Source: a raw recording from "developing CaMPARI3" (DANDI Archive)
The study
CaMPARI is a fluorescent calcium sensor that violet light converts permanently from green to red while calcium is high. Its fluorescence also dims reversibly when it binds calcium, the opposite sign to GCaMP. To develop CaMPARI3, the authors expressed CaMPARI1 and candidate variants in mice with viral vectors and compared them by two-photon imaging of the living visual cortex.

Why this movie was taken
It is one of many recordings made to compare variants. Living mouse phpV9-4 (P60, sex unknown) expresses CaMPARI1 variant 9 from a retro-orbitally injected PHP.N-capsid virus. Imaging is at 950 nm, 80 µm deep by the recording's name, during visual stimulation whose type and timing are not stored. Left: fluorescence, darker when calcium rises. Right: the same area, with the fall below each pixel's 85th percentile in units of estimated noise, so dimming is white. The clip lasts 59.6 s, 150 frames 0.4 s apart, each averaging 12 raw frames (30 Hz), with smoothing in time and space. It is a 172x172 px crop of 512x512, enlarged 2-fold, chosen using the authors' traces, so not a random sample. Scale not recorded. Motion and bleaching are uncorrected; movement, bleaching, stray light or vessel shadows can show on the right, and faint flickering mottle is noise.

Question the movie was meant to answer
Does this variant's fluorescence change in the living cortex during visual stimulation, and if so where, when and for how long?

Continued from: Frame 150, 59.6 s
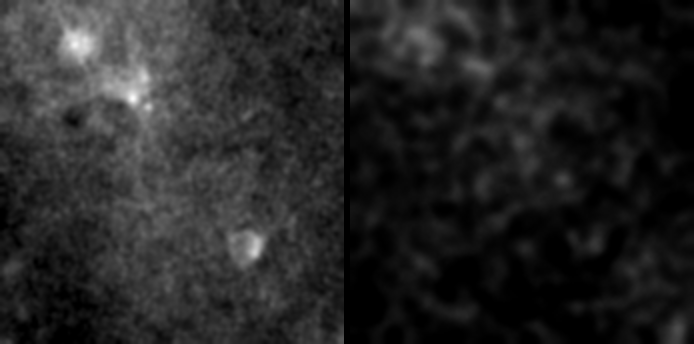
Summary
When a cortical neuron spikes, calcium enters through voltage-gated channels and binds CaMPARI1 variant 9, which dims reversibly; brightness returns as pumps and exchangers clear the calcium. One isolated neuron, probably in layer 1 or shallow layer 2, did this repeatedly. It was already dimmed at 0.0 s, brightened a little by 1.6 s and then held a raised-calcium level to about 8 s. It dimmed again from about 8.4 s, was dimmest at 11.6 s, and had recovered by 16.4 s. It then stayed mostly quiet until about 29 s, with brief shallow dips near 19.6 and 27.6 s that may be movement. A third, longer episode grew from about 30 s, was flat at its strongest from about 38.5 to 44.5 s, and declined with pauses to rest by about 55.6 s. The long, flat phase suggests sustained firing that tapered off. A faint body beside this neuron dimmed and recovered with it, and the surrounding tissue lost up to about 8% of its light, less with distance. Two brighter labelled bodies only faded slowly; late dimming of one fits movement at least as well as calcium.

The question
The movie answers this partly. Fluorescence does change, convincingly in one neuron: from before 0.0 s to 16.4 s, with two lows, and from about 29 to 55.6 s. In the long episode its brighter side fell to about two fifths of its quiet contrast over the tissue around it. The frames at 34.4, 44.4 and 51.2 s show its growth, strong phase and decline. Recovery argues against bleaching, and the bright bodies' lack of matching dips argues against a lamp change or a focus shift of the whole field. Calcium is therefore the likeliest cause for the soma. The wider, weaker dimming could be neuropil calcium or extra blood in overlying vessels, which makes even GFP appear to dim during gratings (PMC12119086). Without stimulus times, spontaneous activity cannot be told from a visual response. One cell in a selected crop cannot show how common such responses are.

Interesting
1. The same neuron recovered at different speeds: more than half of the second recovery took about two seconds, while the third took about eleven. Purified CaMPARI1 releases calcium with a time constant near 3.4 s (PMC6202339), and in another recording from this mouse a neuron took about nine seconds to recover halfway. Different firing patterns are therefore likelier than a fixed sensor decay, but slow release may shape both. Moderately sure; test with simultaneous cell-attached recording and known stimuli.

2. A faint body one or two soma widths away dimmed in step with the neuron, more than the tissue around it, and the surrounding tissue dimmed too. In the other recording from this mouse, a neuron that dimmed as strongly left its surroundings almost unchanged, so optical blur alone is a poor explanation. A coactive neighbour, a dendrite of the same cell, active neuropil or a vessel shadow are all possible. The shared timing is fairly sure, its cause not; test with volumetric imaging, a calcium-insensitive label and labelled vessels.

3. The two brightest bodies showed no matching dips while their dimmer neighbour responded. They could be silent or differently tuned neurons, cells in which abundant sensor buffers calcium, or non-neuronal cells. Their lack of response before the last few seconds is fairly sure, its cause unknown; test with cell-type markers, varied stimuli and electrically evoked spikes across expression levels.

